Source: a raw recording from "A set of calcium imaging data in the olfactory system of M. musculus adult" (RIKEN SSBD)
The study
In vivo two-photon GCaMP imaging of sensory neuron cell bodies, their axon terminals in glomeruli, and mitral/tufted cells, comparing activity during nasal airflow (natural breathing, artificial sniffing or continuous flow) and during odors at several dilutions.

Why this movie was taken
It is one trial of a concentration series that also includes octylamine dilutions and a no-odor blank. A living, tracheotomized mouse expressing GCaMP3 (brighter when calcium rises) was given 'Pna' (probably phenethylamine) at 1:300; odor and dilution are inferred from the file label. The target is inferred to be mitral/tufted cell dendrites in glomeruli; no structure is labelled. Artificial sniffing is inferred at one cycle per 0.6 s. Stimulus times were not recorded; onset near 55 s is inferred from sampled trials of the series, and the odor's end is unknown. Both panels show the same 509 x 24 µm strip. Top: gray fluorescence, lightly smoothed. Bottom: dF/F against the 48-53 s mean, blurred (black no change; red +30%, yellow +80%, white +150% or more; blue -25%, cyan -50%). The 207 frames, 0.106 s apart, each average 3 scans and cover 48.0-69.8 s of a 73 s recording. No motion or bleaching correction, so drift or bleaching may mimic signal changes.

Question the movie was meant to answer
Does fluorescence along the strip change during the trial, and if so where, when, in which direction, and is there any rhythm matching the sniff cycle?

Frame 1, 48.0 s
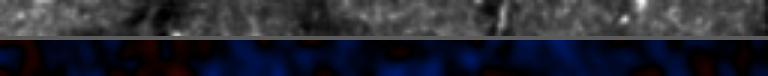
The strip probably crosses several glomeruli of the olfactory bulb, where sensory axons expressing one odorant receptor release glutamate onto the apical dendrite tufts of mitral and tufted cells. Excitation there opens calcium-permeable channels, and GCaMP3 brightens as calcium rises, while periglomerular and short-axon cells restrain the output through inhibition. In other work, airflow alone can drive this circuit, because many sensory neurons respond to mechanical pressure as well as odor, so each artificial sniff (about 0.6 s) may deliver a small pulse of input even in clean air. The experiment asks what a strong dose of an amine, probably phenethylamine, adds to or takes away from that rhythm, and in which glomeruli.

At this moment, before the inferred odor onset, the dendrites appear to be at rest. Their baseline GCaMP3 forms a mottled, fine-grained neuropil, with a few brighter spots and processes, and dark gaps that are probably blood vessels or spaces between glomeruli. Most of the strip sits slightly below its own 48–53 s mean, with weak positive patches mainly toward one end, and no glomerulus-sized region stands out as active. The shallow dip could be a low phase of the sniff cycle, but noise or slight tissue movement would look the same in one frame.

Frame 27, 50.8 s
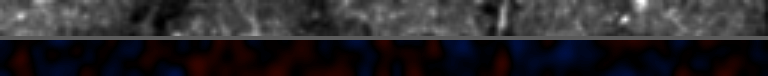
The mitral/tufted dendrites already follow the inferred sniff cycle before any odor, brightening and dimming about every 0.6 s without lasting change. In the territory between the second dark gap and the slender process, GCaMP3 peaks near 48.2, 48.8, 49.4, 50.0 and 50.6 s, swinging about 6% either side of its mean. The dip at 48.0 s was therefore one trough of this rhythm. The tissue past the process pulses almost together with it, whereas the stretch between the two dark gaps lags by about 0.15 s, so territories can look out of step in any one frame.

In other work, airflow entrains sensory neurons without odor, partly through mechanosensation, and mitral and tufted cells prefer different sniff phases (PMC7378796). Sniff-driven input to each glomerulus, shaped by local inhibition, is thus the likely source. The sharper structures shift sideways only about 0.1 µm with the rhythm, but movement in depth is not excluded. These pulses set the background that an odor response must exceed.

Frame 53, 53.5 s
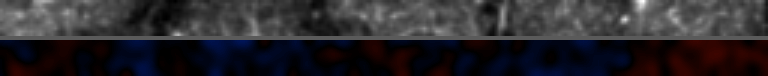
The mitral/tufted dendrites keep pulsing with each inferred sniff, and differences in timing and strength mark territories that probably correspond to separate glomeruli. The tufts between the second dark gap and the slender process peak near 51.3, 51.8, 52.4 and 53.0 s, swinging from about −8% to +8%. The stretch between the two gaps follows each pulse by about 0.15 s, reaching +6% near 52.5 and 53.2 s. The territory beyond the brightest spots runs slightly ahead, with a peak of +6% at 51.7 s and a low of −8% at 52.6 s, and the tufts just past the process share the main timing but pulse more weakly.

Each patch is roughly 80–110 µm wide, about one glomerulus, and some edges fall at the dark gaps. A steady delay for each patch favours shared input to each glomerulus's tufts, driven by airflow and shaped by local inhibition, over random noise, although tissue movement in depth could contribute.

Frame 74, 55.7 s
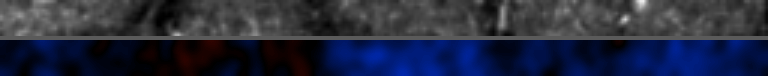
Around the inferred odor onset, the mitral/tufted tufts between the second dark gap and the slender process lose a sniff pulse and start to sink, which may be the beginning of suppression. They pulse normally to +9% at 54.2 and 54.8 s, but the pulse due at 55.4 s only reaches baseline, and by 55.7 s the whole territory is about 11% below its mean, deeper than its usual troughs of 6–8%. The territory beyond the brightest spots is also low, at about −9%, while the stretch between the two gaps still pulses to +4%.

The sharp edge at the second gap suggests a glomerulus-specific change, and its speed and regional pattern argue against bleaching. If the amine excites glomeruli elsewhere, short-axon and periglomerular cells could be inhibiting these tufts, or their airflow-driven input could be weakening. In the series' no-odor trial, the same territory also begins to sink between 55 and 56 s, so a switch in the air stream may contribute. Only greater depth and persistence would support an odor effect.

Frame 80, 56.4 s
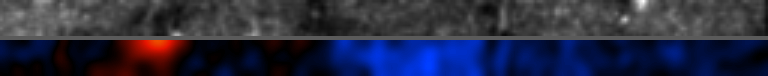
The mitral/tufted dendrites now diverge: one territory sinks further and stops pulsing, while a small site at the first dark gap brightens. Between the second gap and the slender process, GCaMP3 falls from about −11% to −17%, with patches near −23%, without rebounding over 0.7 s, slightly longer than one inferred sniff. The slender process dims too, so it may carry a dendrite of the same suppressed glomerulus. The stretch between the gaps still pulses to about +5% near 56.2 s, so tissue that simply stopped moving would not explain the lost rhythm. In other work, suppressed mitral/tufted calcium nearly always came with reduced glutamate input (PMC8059884), so lost airflow drive is at least as likely as lateral inhibition.

At the first gap, the signal climbs from near baseline to roughly +35–40%, strongest at the strip's edge, probably from an active dendrite or glomerulus just outside the strip or focal plane. The octylamine trials show the same early rise and the no-odor trial does not, which favours odor over focus drift. The gap's dim baseline exaggerates dF/F.

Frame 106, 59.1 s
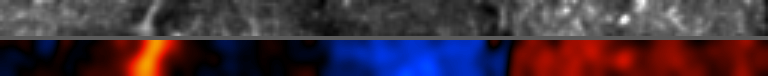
The mitral/tufted dendrites now show three distinct responses, pointing to glomerulus-specific control. Between the second gap and the slender process, GCaMP3 settles 17–19% below its mean for about 2.5 s, and its sniff pulses almost vanish, from about 6% to under 1%. That favours lost airflow drive or sustained inhibition. The indicator may also be near its dimmest level, hiding small pulses.

The tissue beyond the brightest spots does the opposite, firing a small pulse with each inferred sniff from 56.6 s, at 57.2, 57.8, 58.4 and 59.0 s, growing from about +9% to +17%. The territory just past the process is weakly low and almost without pulses until 58.8 s, then jumps to roughly +20% by 59.1 s. The rise stops sharply at the suppressed border, as expected if tufts sharing one input are recruited together; what triggers it is unclear.

At the first gap, brightness stays at the strip's edge until 58.1 s, then spreads along a slanted process that reaches about +60%, perhaps a single dendrite loading with calcium.

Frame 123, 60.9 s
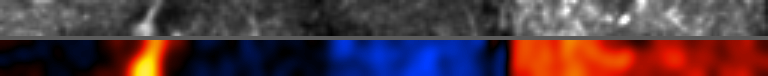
The mitral/tufted dendrites just past the slender process are building up calcium in sniff-timed steps, probably because successive sniffs add input faster than calcium and GCaMP3 recover. Pulses peak near 59.2 and 59.8 s at just over +20%, at 60.4 s at about +33%, and the next is already above +40% at 60.9 s. Spacing near 0.6 s fits the inferred sniff cycle. The tissue beyond the brightest spots pulses to about +20% each cycle but peaks roughly 0.2 s earlier, although the two were nearly together before the odor. The odor has therefore probably delayed input to the newly excited glomerulus within the sniff, or slowed its rise.

Across the border, the suppressed tufts stay 17–19% down without following these steps, which favours lost input or local inhibition over a strip-wide artefact. The process at the first gap climbs to about +95–100% by 60 s and holds, brightest at its widened end, consistent with continuing calcium entry. Octylamine lights the same process, making focus drift an unlikely cause.

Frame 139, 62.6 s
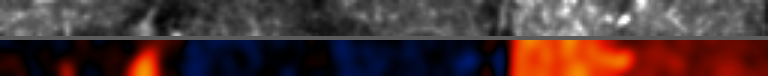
The suppressed mitral/tufted tufts abruptly regain calcium, probably because excitatory input returns or inhibition lifts. They stay about 16–18% down until 62.2 s, then climb to about −4% across the whole territory by 62.6 s. In the series' no-odor trial this territory recovers near 61.4 s, and octylamine excitation collapses near 61.5–62 s, so the stimulus has probably just ended. Such a fast, shared rise suggests returning sniff input, not slow recovery from bleaching.

Excitation past the slender process continues as sniff-timed pulses of about +48%, +56% and +58% at 61.0, 61.6 and 62.2 s. The tissue beyond the brightest spots instead gives one large pulse, about +42% at 61.9 s, then drops to +15% while its neighbour stays high. A brief burst as odor leaves is one possible cause; separate glomerular control is supported.

The process at the first gap falls from about +100% to +50%, fading sooner in its thin shaft than its widened end, as its drive probably wanes. A second small process, on the far side of that gap, starts to brighten at 62.4–62.6 s.

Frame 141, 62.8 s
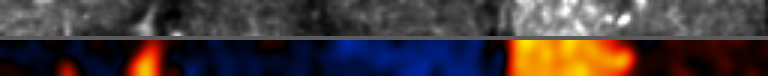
The mitral/tufted tufts pull apart again: the excited territory past the slender process gains calcium while its neighbours on both sides lose it. Its GCaMP3 climbs from about +43% to +62%, locally near +70%, in 0.2 s, the strongest response so far. This is the next pulse in its sniff-timed series, probably fresh input arriving before the last load clears.

The recovered tufts slip back from about −4% to −10%. A swing of this size and speed resembles their sniff rhythm before the odor, so it probably marks the first returning pulse around a still lowered mean. The tissue beyond the brightest spots drops from about +15% to +4%. Opposite changes across sharp borders argue against bleaching or a strip-wide brightness change. Separate sniff timing in each glomerulus could explain them, as could lateral inhibition recruited by the active glomerulus.

The process at the first gap stops fading and edges up to nearly +70%, so its drive has probably not ended. The second process beyond that gap stays faintly lit.

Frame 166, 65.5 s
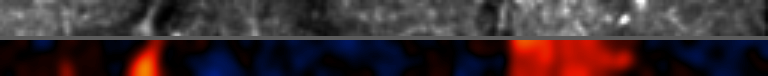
The mitral/tufted circuit is pulsing strongly with each inferred sniff, while its sustained excitation passes its maximum and begins to wane, probably because drive is fading. Past the slender process, GCaMP3 peaks at about +65% near 63.4 and 64.0 s, then +58% and +51% at 64.6 and 65.1 s. The troughs between deepen from about +44% at 63.1 s to +25% at 65.5 s, as expected if calcium clears faster than each sniff renews it.

The formerly suppressed tufts pulse again too, between about −10% and −3%, reaching −2% by 65.5 s. Their peaks fall about 0.2 s away from their neighbour's, so the two look nearly opposite. Before the odor they pulsed together, and in the no-odor trial they stay together. The odor has therefore probably shifted the excited glomerulus's sniff timing, which mutual inhibition is not needed to explain.

The tissue beyond the brightest spots settles slightly below baseline after 64.5 s. The process at the first gap regains about +80% near 64 s, then declines to +54%, and the smaller process beyond it peaks near +20%.

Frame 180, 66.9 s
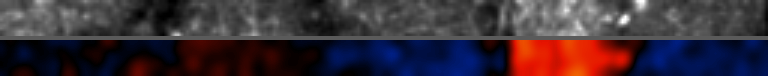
The excited mitral/tufted tufts past the slender process keep pulsing at the inferred sniff rate while each pulse shrinks, probably because every sniff renews a weakening input. GCaMP3 peaks at about +47% near 65.8 s, +42% near 66.4 s and rises only to about +33% by 66.9 s, with troughs falling from +22% to +13% at 66.7 s.

The formerly suppressed tufts swing between about +3% and −8%, usually in opposition. The stretch between the gaps peaks close to the excited territory, near +4%, whereas the tissue beyond the brightest spots dips at each of its peaks. Different sniff phases explain this most simply; lateral inhibition could add to it. The drop from 66.4 to 66.7 s halves in about 0.2 s, near GCaMP3's own decay in cultured heart cells (PMC4630588), so calcium clearance alone could produce it.

The process at the first gap fades almost steadily, from about +55% to +10–20%, halving in roughly 0.7 s. Its drive has probably stopped and calcium is being cleared.

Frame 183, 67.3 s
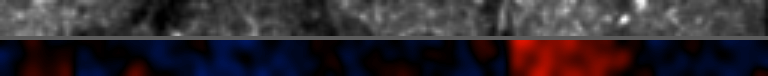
The excited mitral/tufted tufts complete another pulse, probably because calcium is cleared between sniff-driven inputs. Past the slender process, GCaMP3 holds near +33% through 67.0 s, eases to about +26% by 67.2 s and reaches about +15% at 67.3 s. This low comes 0.6 s after the 66.7 s trough, continuing the match to the inferred sniff cycle.

The formerly suppressed tufts are lowest near 67.0 s, at about −10%, and return almost to baseline by 67.3 s, while the tissue beyond the brightest spots also recovers. This opposition fits different sniff phases, or lateral inhibition easing as the active glomerulus quiets. The stretch between the gaps instead falls from slightly raised to slightly low.

The excited processes dim without obvious sideways displacement, which favours calcium over lateral movement, though movement in depth is not excluded. The process at the first gap stays only weakly raised, consistent with its drive having ended.

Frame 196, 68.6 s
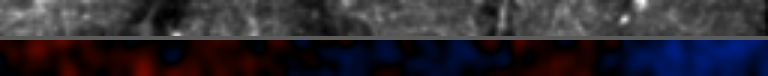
The excited mitral/tufted tufts are losing their sustained calcium load while still pulsing, probably because odor drive has faded or adapted and mainly sniff-timed input remains. Past the slender process, GCaMP3 peaks at only about +20–24% near 67.6 and 68.2 s, and falls to about +2–3% at 67.9 and 68.6 s. Troughs about 0.6 s apart continue the sniff rhythm.

The formerly suppressed tufts remain nearly opposite, rising to about +3–5% at 67.4 and 68.0 s and to baseline again near 68.5 s, close to their neighbour's troughs, with lows of about −8% between. Their mean is now only a few percent below where it began. Such a fixed offset fits two glomeruli driven at different sniff phases; it does not require one to inhibit the other.

The tissue beyond the brightest spots sinks to about −9% by 68.6 s with only faint pulses, from weak lingering suppression, bleaching or drift. Only weak signal flickers at the first gap.

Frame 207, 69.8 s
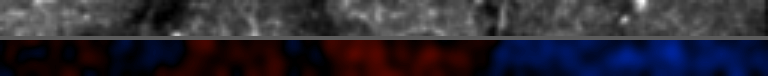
The sustained excitation past the slender process has gone, leaving mitral/tufted tufts that swing around their own baseline, probably because odor drive has ended or adapted while sniffing continues. GCaMP3 there reaches only about +11% at 68.7 s and +8% at 69.4 s, drops slightly below baseline between them, and ends near −7%. The 0.6 s spacing extends the sniff-rate rhythm.

The formerly suppressed tufts run nearly opposite, at about −8 to −10% shortly after those peaks, +1% near 69.2 s and +6% at 69.8 s. Swings of this size match their rhythm before the odor, so they have largely regained normal airflow-driven pulsing, without a clear rebound. What has not returned is the shared timing: the neighbours pulsed together at first and are still about 0.2 s apart. A lasting delay in the excited glomerulus's input is the simplest guess.

The tissue beyond the brightest spots stays about 5–11% low throughout, from lingering suppression, bleaching or drift. The process at the first gap remains near baseline, consistent with its calcium having cleared.

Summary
Olfactory sensory axons excite mitral/tufted dendrites within each glomerulus, while local interneurons restrain them. The imaged strip probably crosses several glomeruli. From 48 to 55 s, these presumed dendrites pulsed by about 3–7% every 0.6 s, probably driven by sniffed air, with a fixed delay in each territory. From about 55.4 s, the territory between the second dark gap and the slender process lost its pulses and fell, staying 16–19% down from about 56.4 to 62.2 s. It then regained its pulses around a lowered mean that slowly recovered. The tissue beyond the brightest spots gave growing sniff-timed pulses from 56.6 s, one +42% pulse at 61.9 s, then sank slightly below baseline. The territory just past the process became excited at 59 s, rose in sniff-timed steps to +65% near 63.4 s, and faded by 69 s. A process at the first gap brightened from about 56 s, reached +95–100% near 60 s, dipped near 62.4 s, recovered and faded by 67 s. A smaller process beyond that gap lit weakly from 62.4 to about 66 s.

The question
Yes for the changes and rhythm; partly for their cause. Fluorescence changes by territory and in both directions: suppression is starting at 55.7 s, excitation and the lit process are strong at 62.8 s, and opposed neighbours appear at 66.9 and 69.8 s. A rhythm of 0.60 s is present from the start, disappears only in suppressed tufts, and is largest in the excited territory. Sharp borders, opposite signs and local loss of rhythm argue against bleaching or uniform movement, though sniff-locked movement in depth could add to the pulses. The series' no-odor trial shows no lit process and no large excitation. It does show a shallower fall, about 9% with pulses kept, in the same territory from 55 to 61.4 s, and a mild rise in its neighbour. Air switching or residual odor therefore explains part of the response; the deeper suppression, strong excitation and lit process are probably odor-driven. Stimulus times remain inferred.

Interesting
1. Suppression preceded its neighbour's excitation by about 3 s and erased the sniff pulses, so that neighbour's activity probably did not start it. Lost airflow-driven input, or inhibition from glomeruli outside the strip, could. In other work, suppressed mitral/tufted calcium nearly always came with reduced glutamate input (PMC8059884). Timing confidence is high; cause is low. Image glutamate on these tufts and sensory terminals in the same glomeruli, and block GABA receptors locally.

2. The excited territory and its suppressed neighbour pulsed together before the odor but about 0.2 s apart from 62.8 s to the end, while in the no-odor trial they stayed together. The odor may have shifted one glomerulus's sniff phase, outlasting the stimulus; slower rise or mutual inhibition is possible. Confidence in the shift is high, in the cause low. Record sniff phase, image faster with a calcium-insensitive reference dye, and vary the sniff period.

3. One slanted process at the first gap gave two waves, the second after the probable end of the stimulus near 61.5 s. Octylamine trials show the same two waves and the no-odor trial none, so focus drift is unlikely. It may be a single dendrite with separate responses to odor arrival and removal. Confidence in the response is high, in its identity low. Vary odor duration, and trace the process to its cell body with volumetric imaging.

